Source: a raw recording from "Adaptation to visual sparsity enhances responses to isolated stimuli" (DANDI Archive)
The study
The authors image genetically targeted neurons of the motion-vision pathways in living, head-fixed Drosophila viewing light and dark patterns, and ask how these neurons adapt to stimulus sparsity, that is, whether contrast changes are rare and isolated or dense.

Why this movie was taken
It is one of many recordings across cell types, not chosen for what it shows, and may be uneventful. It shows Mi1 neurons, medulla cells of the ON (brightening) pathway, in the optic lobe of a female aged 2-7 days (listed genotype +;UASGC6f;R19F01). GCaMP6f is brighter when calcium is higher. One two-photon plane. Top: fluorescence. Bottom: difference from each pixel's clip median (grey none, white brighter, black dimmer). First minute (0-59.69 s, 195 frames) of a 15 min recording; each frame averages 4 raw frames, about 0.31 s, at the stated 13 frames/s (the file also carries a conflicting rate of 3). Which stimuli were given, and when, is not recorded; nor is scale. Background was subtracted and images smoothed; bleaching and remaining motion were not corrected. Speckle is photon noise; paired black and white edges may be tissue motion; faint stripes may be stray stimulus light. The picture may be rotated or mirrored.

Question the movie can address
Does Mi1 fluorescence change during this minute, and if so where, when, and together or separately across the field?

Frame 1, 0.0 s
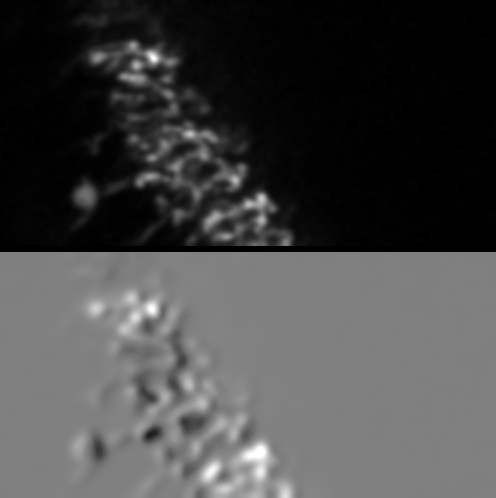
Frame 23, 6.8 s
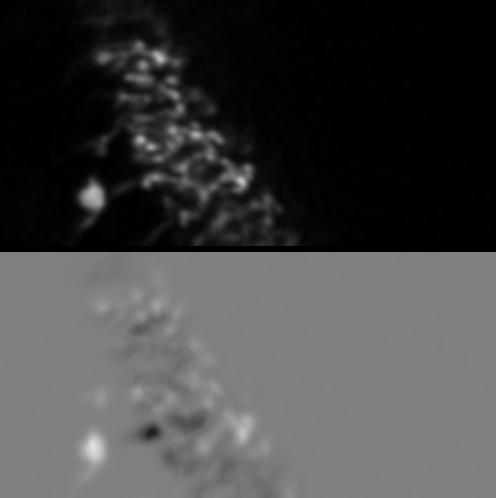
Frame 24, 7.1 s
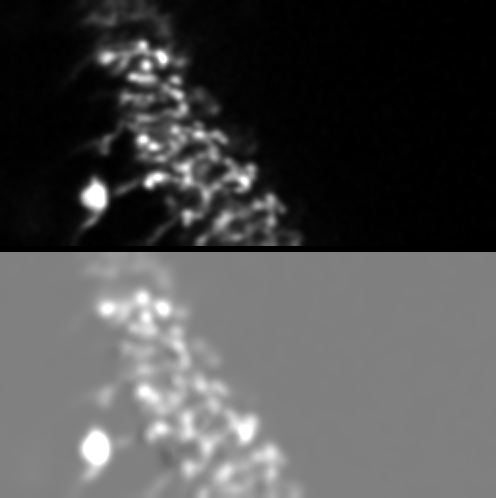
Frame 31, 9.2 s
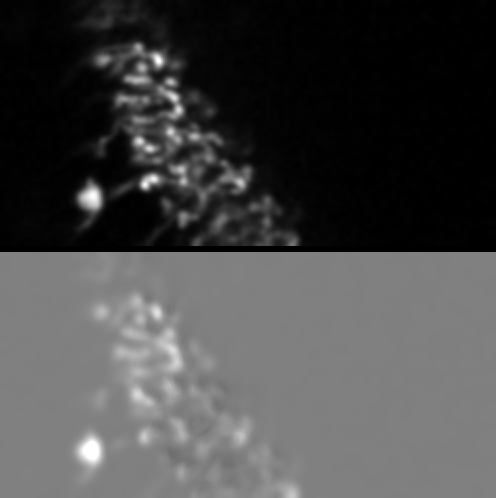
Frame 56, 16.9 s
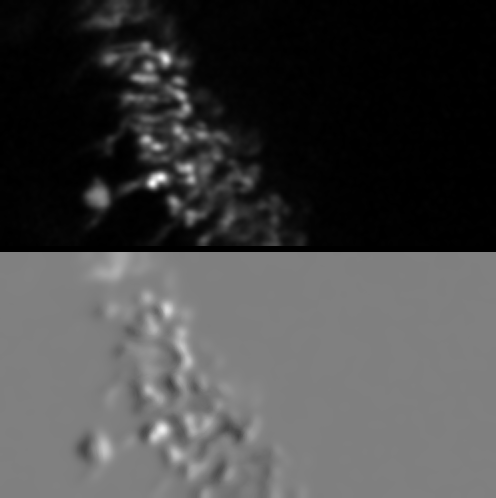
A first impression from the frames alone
The 24 s repeat holds from about 13 s onward, but the first 12 s do not match the same phases later. Seen: phases 24 s apart look alike for 16.9/40.9 s, 20.3/44.3 s, 23.7/47.7 s, 25.5/49.5 s, 28.9/52.6 s and 33.8/57.8 s. The opening differs. Middle and entry arbors are well below median at 1.5-3.4 s but at or above it at 26.5-27.1 s and 51.1 s. Arbors between the middle and the uncut end are strongly high at 10.2-11.7 s but near or below median at 33.8-35.7 s and 57.8-59.7 s. The shared rise at 7.1 s still falls on the later grid. Inference: either a non-repeated stimulus component ran early, or the same input met cells in a different adaptation state, which is the study's question. A change in gaze or image plane could also reassign columns. The notes called the repeat partial without saying where it fails.

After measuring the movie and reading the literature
Early mismatch partly reflects a shifted image plane
In one fly, visual neurons repeat a spatial pattern every 24 seconds, and the film's first seven seconds fail to match mainly, it seems, because the imaged tissue was still shifting and the visual stimulus had probably not begun, while a further mismatch at about 10-12 seconds stays unexplained.

What could not be tested comes first: no stimulus log, no z-stack, no eye record, and only the first of 15 minutes. Causes are therefore inferred.

Mi1 cells carry local brightening into the motion pathway, so a repeating stimulus should brighten the same columns at the same phase. In this one fly it does. Shared rises come about every 6 s and the spatial pattern recurs at 24.0 s: 14 of 14 blocks between 12 and 33 s are positive. The repeat is carried mainly by the lower half of the band; in the top half it is near zero from 13 to 25 s. No other movie shows it (0 of 5).

The brightness differences named by the first reader are in the pixels, but the opening is not uniformly different. Blocks from 6 to 9 s match (0.32, 0.40), and the shared signal repeats from about 4 s. What fails is 0-6 s and, more weakly, 9-12 s. The repeat also fails at 33-36 s, the same phase as 9.5-12 s, across the whole band. Against treating that phase as simply unreliable, the top half fails at 9.5-12.9 s (-0.46) but repeats at 33.5-35.9 s (+0.50).

For the first seconds the imaged tissue was different. Fine structure against a held-out template is 0.62, 0.75 and 0.86 in the first three 3 s blocks and 0.92-0.97 in all 17 later ones. Later frames equally dim or equally shifted sideways stay at or above 0.88. Smooth changes in activity alone predict 0.79-0.89 at 0.9-3.1 s, against 0.57 observed, so activity accounts for part only; by 4.9-6.8 s the gap is small. An axial shift is the likely reading.

Regular events begin at 4.0-5.2 s in 4 of 4 other clips starting at time zero, and the other Mi1 clip shares the lead-in and 6 s grid. So 0-4 s probably precedes the stimulus. However, three of those four clips start high and decay, unlike this one.

At 9.5-12.5 s the tissue is nearly stable and the bright patch is mostly real. The level between events is raised in the first block in both Mi1 flies (1.29 then 0.77, 0.77; 1.48 then 0.84, 0.76). A decaying onset response fits, but so do bleaching, gaze and residual shift, and the correction for shift gave opposite answers. Nothing singles out sparsity adaptation.

The record reports none of this; the paper was not found. Mi1 transients with plateaus (PMC13211874) and axial artefacts (PMC7318612) are known. Verdict: at 0-7 s mainly tissue shift plus probable pre-stimulus time; afterwards an unexplained remainder in one fly.

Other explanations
1. A non-repeating early stimulus component: likely in some form for 4.3-7.1 s, since both Mi1 flies show that interval off the 6 s grid; about 20% for 9.5-12.5 s. Untested without the log.
2. Adaptation to stimulus sparsity (the study's question): about 7%. Nothing here identifies sparse or dense stimuli.
3. Residual tissue shift at 9.5-12.5 s: about 15%. A z-like mode is still 0.17-0.25 there and correlates -0.57 with the same arbors after 12 s. Removing it raises lag-24 r from 0.18 to 0.49 if fitted after 12 s, but leaves 0.16 if fitted to the whole clip: contradictory, so unproven.
4. Gaze shift reassigning columns: about 20% as contributor; would suit the 33-36 s failure too. No eye or head record, so untested.
5. Noise: unlikely (14 of 14 positive blocks in 12-33 s).

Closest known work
PMC13211874 (opened, selected passages; nearest for biology): Mi1 GCaMP6f answers full-field light with a transient that falls to a plateau. Same: cell type, indicator, method. Differs: different stimuli; no comparison of first and later cycles in the passages read.
PMC7318612 (opened, selected passages; nearest for the artefact): axial shifts of a few microns change apparent synaptic calcium signals. Same: the kind of artefact. Differs: mouse cortex, and a reference volume that this clip lacks.
PMC8438216 and PMC12648594: seen in searches, not opened.
Left as new: nothing established; only the unexplained 9.5-12.5 s patch in one fly.

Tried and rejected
Rigid registration with dx, dy and time removed: 0-6 s rises only to 0.14 and 9-13 s falls to -0.04.
Local patch re-alignment did not restore structure at 0-3 s: 0.56-0.87.
z-like mode regression: sensitive to fit window and partly circular; not used as proof.
Epoch matrix: blocks 24 s apart correlate 0.26-0.50, but some neighbouring blocks reach 0.59, so this measure favours 24 s only modestly.
24 s pattern repeat in other movies: 0 of 5.
Top half alone: r at 12.9-25 s is only -0.05 to 0.11, so the mid-clip repeat is carried by the bottom half.
First version of this report said the 9.5-12 s phase is not special to the opening; the top-half test contradicts that and it is withdrawn.
Processing: frames average 0.31 s and were smoothed; neither can create a 24 s pattern or early structure loss. One plane makes axial shift look like activity. The first-minute excerpt allows at most two later returns of a phase. The median reference makes 'high' and 'low' relative to the clip; the lag tests used registered top-panel intensity instead. The authors' alignment was applied beforehand and its effect is unknown. Saturation 0.02% of pixels.

